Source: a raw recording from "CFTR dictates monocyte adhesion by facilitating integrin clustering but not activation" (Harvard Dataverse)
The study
The authors ask how the chloride channel CFTR, mutated in cystic fibrosis, affects monocyte adhesion and the integrins involved. Flow-chamber recordings were made on three experiment days, with or without the chemokine CCL2 and with 0, 10 or 50 uM CFTR inhibitor.

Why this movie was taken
It is one of several fields of the condition without CCL2 (inferred from the folder label NA) and without inhibitor, experiment of 2022-09-14. 'Adherence' is the assay name, not a description of each cell. The monocyte source is not recorded for this assay. The paper describes a chamber coated with P-selectin and ICAM-1. Transmitted light with DIC-like relief, no fluorescence; integrins are not labelled. Dark bands at top and bottom appear to be channel walls. Flow runs right to left (inferred). 512 x 512 px, about 0.97 um per pixel (inferred); 30 raw frames, 0.1 s apart (inferred), 0 to 2.9 s, unregistered, with fixed contrast. No addition during the movie is recorded. Shear stress and time since perfusion began are unknown, cell density differs between fields, and the clip is very short.

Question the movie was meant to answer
Under flow, without chemokine or inhibitor, which monocytes stay in place and which move, and how?

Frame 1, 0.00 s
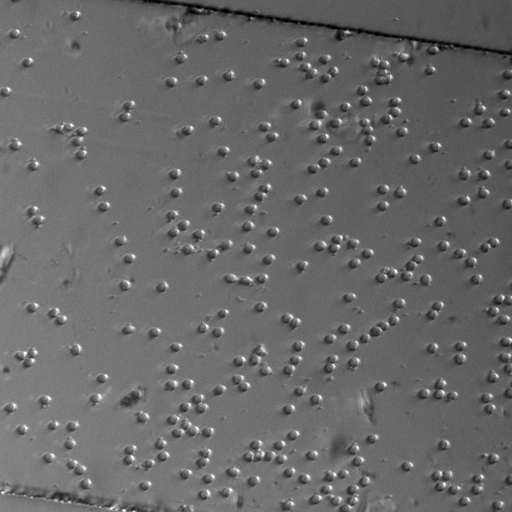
Monocytes have settled on a flow-chamber floor that stands in for inflamed endothelium. The paper describes a coating of P-selectin and ICAM-1. In other work, PSGL-1 on the monocyte forms quick, short-lived bonds with P-selectin, so flow makes the cell roll as bonds break at its rear and form at its front. The β2 integrins LFA-1 and Mac-1 bind ICAM-1, weakly when bent and firmly once extended and opened. Chemokines such as CCL2 normally trigger that switch within seconds through G-protein signalling. Here no CCL2 and no CFTR inhibitor are present, so the field shows baseline adhesion with CFTR free to work, a reference for asking whether the channel restrains or supports integrin activation.

A few hundred monocytes lie at or near the floor, mostly singly, with some in pairs, small clusters and short chains; such groups may arise when bound cells capture neighbours, or may form by chance. Nearly all are round and about 11 µm across, without the flattened edges of spreading cells; a few, such as a short row near mid-channel, look elongated. Roundness fits rolling, recent arrest or loose settling alike, so one frame cannot tell which cells are held, and the unlabelled integrins' state remains unseen.

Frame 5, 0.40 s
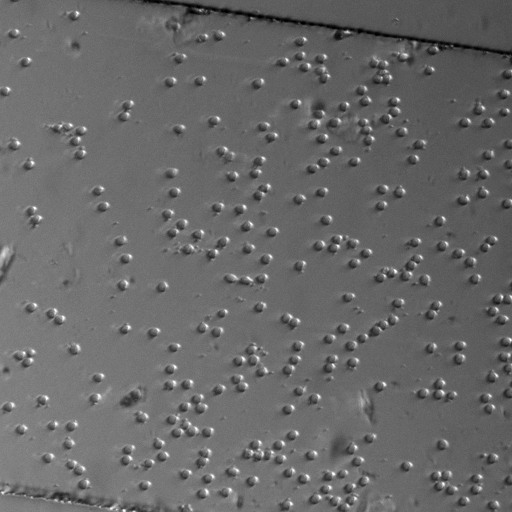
Nearly all the monocytes roll very slowly while a few let go, as expected when short-lived P-selectin–PSGL-1 bonds carry much of the load. Most creep just under 1 µm downstream while the walls and stuck debris hold still; a few creep several µm. The two elongated cells mid-channel do not move, so they seem firmly anchored.

The larger moves come as jumps. One monocyte blurs, moves about 10 µm within 0.2 s, then stops sharply. An isolated one jumps about 13 µm by 0.3 s and stops. Another slips out of a trio, then covers about 15 µm in the last 0.1 s, ending beside a downstream neighbour. In other work on neutrophils, breaking one load-bearing tether gives just such a forward microjump (PMC4928115).

Two cells are lost. One near the upper wall leaves its place by 0.2 s, and its faint trail runs downstream at about 1.1 mm/s. In a cluster nearby, one monocyte slides into a new place at 0.3–0.4 s while a downstream member blurs and is gone, with a trail leading away. Without chemokine, integrins may not secure these cells.

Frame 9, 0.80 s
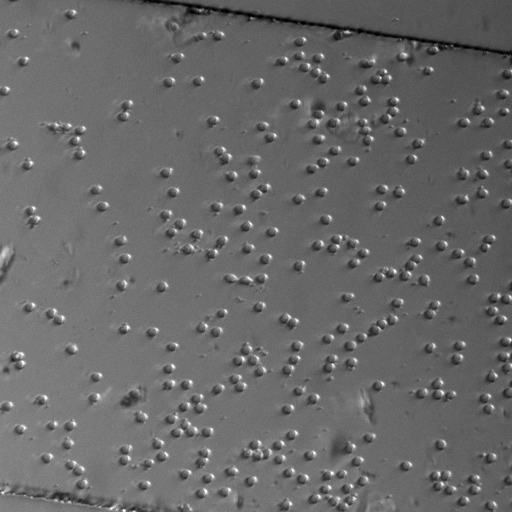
Selectin-type adhesion is again showing both its outcomes: bond failure followed by recapture, and bond failure leading to loss. The monocyte that jumped out of the trio stays sharp beside its neighbour from 0.5 s on, so new tethers, perhaps helped by the neighbour, caught it.

Another isolated monocyte, upstream of the widest empty patch, is gone by 0.5 s. A faint streak runs downstream from its place, and a longer one follows on the same line at 0.6 s. If both are that cell, it travelled at about 1 mm/s, hundreds of times faster than the creepers, so nothing held it. The faint speck left behind already lay beside the cell at the start, and the cell had just rolled onto it, so it is probably fixed debris rather than membrane torn off at release.

Elsewhere, cells shift within clusters in steps of about 5–10 µm: near the upper wall, and in a touching trio at the downstream edge that slides together at 0.6–0.7 s. One more from the original trio is blurred in mid-slip at 0.8 s. Most monocytes creep about 1 µm, and the elongated cells hold. Such mixed behaviour suggests few, fluctuating bonds per cell, though integrin state remains unseen.

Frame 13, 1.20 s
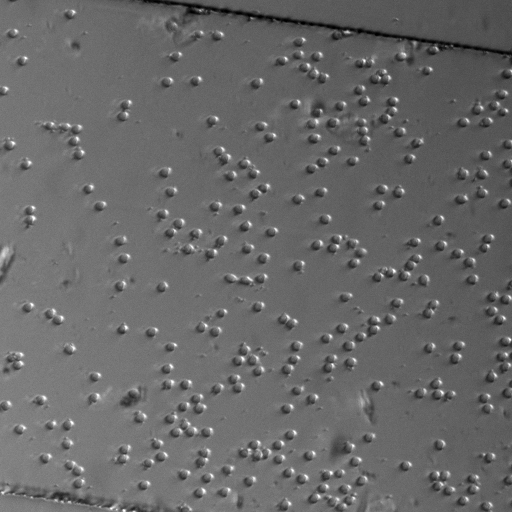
Recapture dominates this interval: when a monocyte's bonds give way, new tethers stop it within about a cell diameter. The monocyte that was blurred in mid-slip at 0.8 s stays blurred at 0.9 s, then sits sharp and almost still from 1.0 s, about 10 µm downstream beside a neighbour. An isolated cell on the downstream side glides about 8 µm, fastest between 0.8 and 1.1 s at some 20–25 µm/s, and then slows, so recapture does not require contact with another cell.

Neighbours also shape the path. In the oblique chain, one monocyte slides about 8 µm late in the interval, passing around the next cell to settle beside it. Near the upstream edge, a monocyte occupies a formerly empty gap from 1.0 s, probably captured from the flow or released from just upstream. Capture is not automatic: a faint long streak at 1.1–1.2 s, probably a free monocyte, crosses the field at about 2.5 mm/s without stopping.

Most others creep about 1 µm, or 2–3 µm/s, and the elongated cells still hold. Selectin tethers turning over probably explain the slips; the firmest holders may also use ICAM-1-bound integrins, but holding alone cannot show that.

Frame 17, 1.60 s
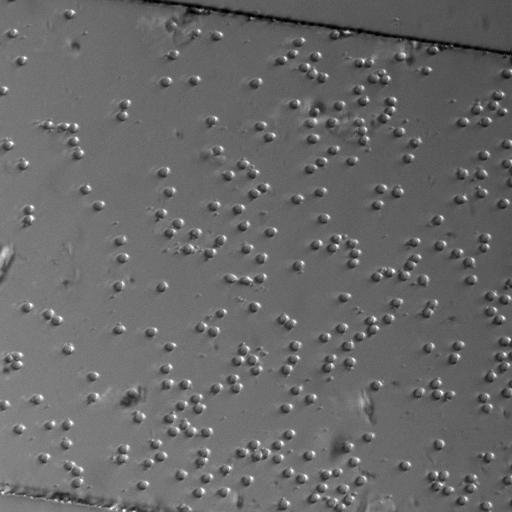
Bond failure returns at the end of this interval, in a cell that has already failed once. The monocyte that jumped out of the trio and was caught at 0.5 s now sits below its partner in an isolated touching pair. It drifts about 3 µm from 1.2 to 1.5 s, faster with each step, as if its remaining bonds were being overloaded; by 1.6 s it has mostly left, and a blurred patch, probably that cell, lies about 15 µm downstream. That implies at least about 150 µm/s, far above creeping speed, so few or no bonds were holding it. Its partner barely shifts, so each cell carried its own load and their contact was too weak to retain it. Whether new tethers will catch it is not yet visible.

Elsewhere, slips stay short. A monocyte in the arched group moves about 2 µm by 1.3 s, then slows as it settles between two neighbours, about 5 µm in all; the neighbours may brake it. One near the upper wall also slips about 5 µm. Most others creep about 1 µm, and the elongated cells hold. Without visible integrins, strong holding cannot be assigned to ICAM-1.

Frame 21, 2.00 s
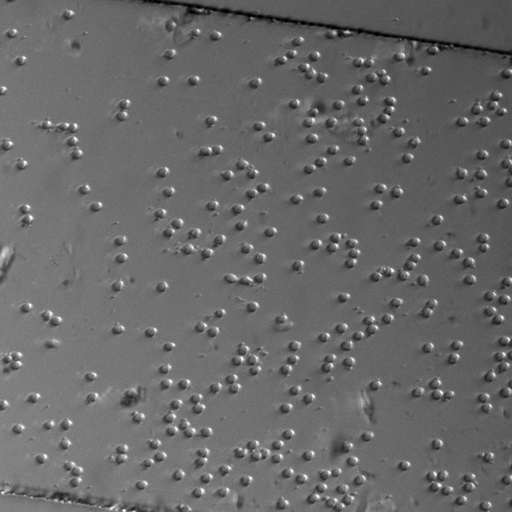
Recapture answers the last failure, while two more monocytes lose their hold. The monocyte that left its touching partner is sharp by 1.7 s on the partner's downstream side, almost against it, and stays there to 2.0 s. New tethers therefore stopped a cell moving at 150 µm/s or more within about 0.1 s, probably helped by the partner.

An isolated monocyte on the sparse downstream side, one of the faster creepers until now at nearly 5 µm/s, is still sharp at 1.8 s, fades at 1.9 s, and by 2.0 s is probably the blurred, stretched shape about 14 µm downstream. Its faster creep suggests that it was weakly held before its last bonds failed together. At 2.0 s the lower cell of a mid-channel pair is also blurred, about 7 µm from its place, apparently swinging beneath its neighbour. Neither has visibly stopped.

One monocyte in a lower cluster instead slides about 5 µm without blurring, consistent with slow rolling. Another body, probably a free monocyte, crosses at about 2.5 mm/s at 1.7–1.8 s and is not caught. Most others creep about 1 µm, and the elongated cells hold.

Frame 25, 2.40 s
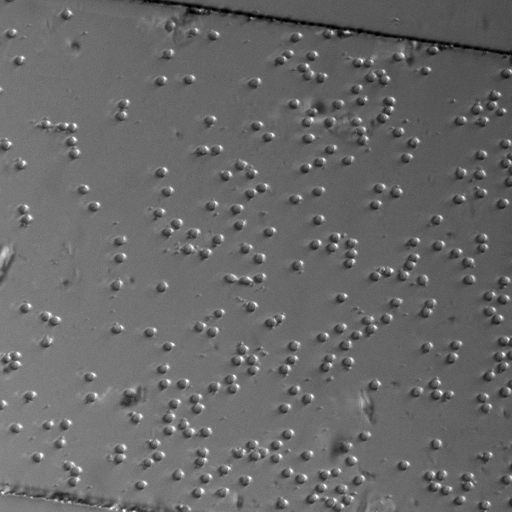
Both monocytes that were slipping at 2.0 s are recaptured, so fresh tethers win this interval. The lower cell of the mid-channel pair swings around its neighbour, reaching its downstream side by 2.1 s, about 14 µm from where it was first held, then moves about 4 µm more before settling against it by about 2.3 s. The neighbour barely shifts, so it probably acts as a pivot and brake while new floor bonds form. This gradual slowing fits tethers accumulating under load rather than one bond catching the cell.

The isolated monocyte downstream also stops, sharp by about 2.2 s and only some 5 µm beyond its blurred position, with no cell beside it. Floor tethers alone can therefore catch a released cell.

I see no clear new release. Several isolated monocytes advance 3–5 µm, one of them smoothly, as in slow rolling; most creep about 1 µm, and the elongated cells hold. Faint streaks at 2.1–2.4 s, probably free monocytes, pass without being caught. Without CCL2, selectin rebinding could explain these catches. Integrins cannot be excluded: in neutrophils, P-selectin binding alone activates nearby β2 integrins within sub-seconds (PMC9692129).

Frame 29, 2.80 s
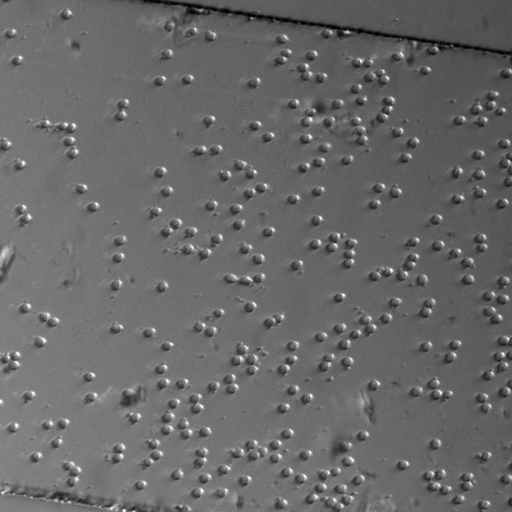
Slip followed by recapture remains the main pattern, and I see no clear loss of a cell to the flow. The isolated monocyte on the sparse downstream side, already caught once at 2.2 s, creeps about 1 µm to 2.5 s, blurs at 2.6 s, and is sharp again by 2.7 s about 5 µm downstream, where it stays. Its outline also changes: an upper projection is no longer evident, so the cell may have turned as old tethers broke and new ones formed. A second slip in one cell suggests that it never built many bonds.

Near the upper wall, an isolated monocyte jumps about 14 µm between 2.5 and 2.7 s and ends sharp with no touching neighbour, again suggesting that floor bonds alone can catch a cell. Its upstream side is drawn to a point, perhaps by a loaded rear tether. Another, at mid-channel, shifts about 6–7 µm and still looks soft at 2.8 s, so its arrest is unproven.

Several others advance 3–5 µm, most creep about 1 µm, and the elongated cells hold. The population thus keeps its mixture of creeping, slipping and rare holding, probably from few, short-lived selectin bonds; CFTR's contribution needs comparison with inhibited cells.

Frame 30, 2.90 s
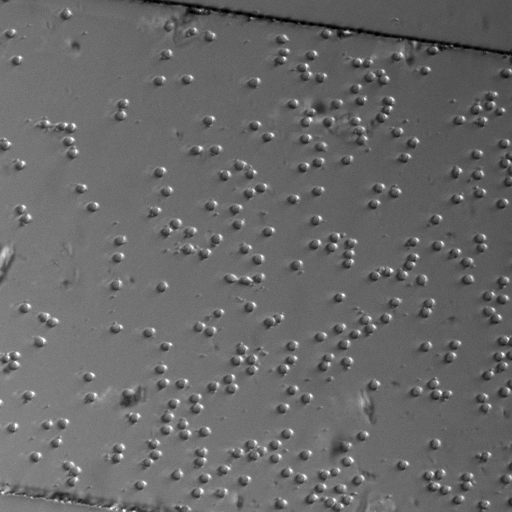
In this last 0.1 s the monocytes slip only a few micrometres, with no clear loss to the flow. The monocyte beside a close pair in the upper mid-channel, blurred at 2.8 s and probably the cell whose arrest was left open, advances another 4 µm and looks sharper, so new tethers are probably slowing it; no later frame can confirm a stop. The downstream member of another pair also advances about 4 µm and parts from its partner, which stays, so each carries its own load. It is the cell that left the trio by 0.4 s and slipped again at 1.6 s, so its hold keeps failing and reforming. Near the upper wall, one monocyte shifts about 2 µm around its neighbour.

Most others move about 0.2 µm, and the elongated cells still hold. Without CCL2, then, most monocytes creep, a minority slip and are usually caught, and few are lost. Short-lived selectin bonds probably explain the slips. ICAM-1-bound integrins may steady the firmest holders, but this 2.9 s clip cannot show that, nor CFTR's role.

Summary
Monocytes on a flow-chamber floor resist drag through short-lived bonds, probably PSGL-1 to the P-selectin described in the paper, and perhaps through β2 integrins on ICAM-1. Rolling needs bonds to break at the rear and form at the front, so load shared by few bonds gives uneven motion. From 0 to 2.9 s nearly all monocytes creep downstream, mostly at 1–4 µm/s (median about 2.4), while the walls and fixed debris stay still. Only a handful do not move measurably.

Against this background, single cells jump. One leaves a trio by 0.4 s and is held beside a neighbour from 0.5 s; the same cell leaves that partner at 1.6 s, is caught by 1.7 s, and slips again at 2.9 s. Three cells leave their places, by 0.2, 0.4 and 0.5 s, and were probably lost to the flow. Two more slip near 2.0 s and are caught by about 2.3 s; one of them slips again at 2.6 s. Faint streaks crossing at up to about 2.5 mm/s are probably free monocytes that are not captured. One last arrest remains unproven. Creep, slip and recapture thus coexist throughout.

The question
Partly answered. Without CCL2 or inhibitor, most monocytes remain on the floor but very few stay in place: comparing 0.00 with 2.90 s, the typical cell has crept about 7 µm. The best holders are the two elongated downstream cells of the mid-channel row and a few round cells; the row's upstream, rounder cell creeps about 3 µm. A minority jump 5–20 µm and usually stop (0.1–0.5, 0.8–1.0, 1.6–1.7, 1.9–2.3 and 2.5–2.7 s); few appear lost (0.2, 0.4 and 0.5 s). In one same-day field with CCL2, nearly nine in ten of the round cells that could be followed moved less than 1 µm in 2.9 s, against about 3% here, so this creep is the chemokine-free state rather than a limit of the assay. Which bonds hold the cells is not shown: integrins are unlabelled, shear is unknown, and 2.9 s cannot separate firm arrest from a pause. CFTR's role needs matched inhibitor recordings.

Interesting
1. Neighbours may brake slipping monocytes. Several stop against another cell (0.5, 1.0, 1.7 and 2.3 s), perhaps through cell–cell PSGL-1/L-selectin bonds, known to support secondary tethering of monocytes (PMC6527602), or shelter from flow. Isolated cells also stop, so confidence is moderate. Tracking at different densities, with and without L-selectin blockade, would test this.

2. Slips recur in the same cells. The trio's monocyte lets go three times and the isolated downstream one twice, the latter after unusually fast creep. Some cells may therefore carry fewer usable bonds, for instance less PSGL-1, or meet patchy coating. The repeats are fairly sure; the cause is not. Longer recordings with PSGL-1 staining of each tracked cell, over an imaged P-selectin coating, would distinguish these. Specks where two departed cells sat were there before they left, so they are not evidence of torn tethers.

3. The most immobile cells include the elongated pair in the row, suggesting that shape change and firm hold go together, perhaps through integrins. Confidence is low, given few cells; they could also be damaged or stuck non-specifically. β2-blocking antibody, an open-integrin reporter antibody and a viability dye, over longer recordings, would tell.

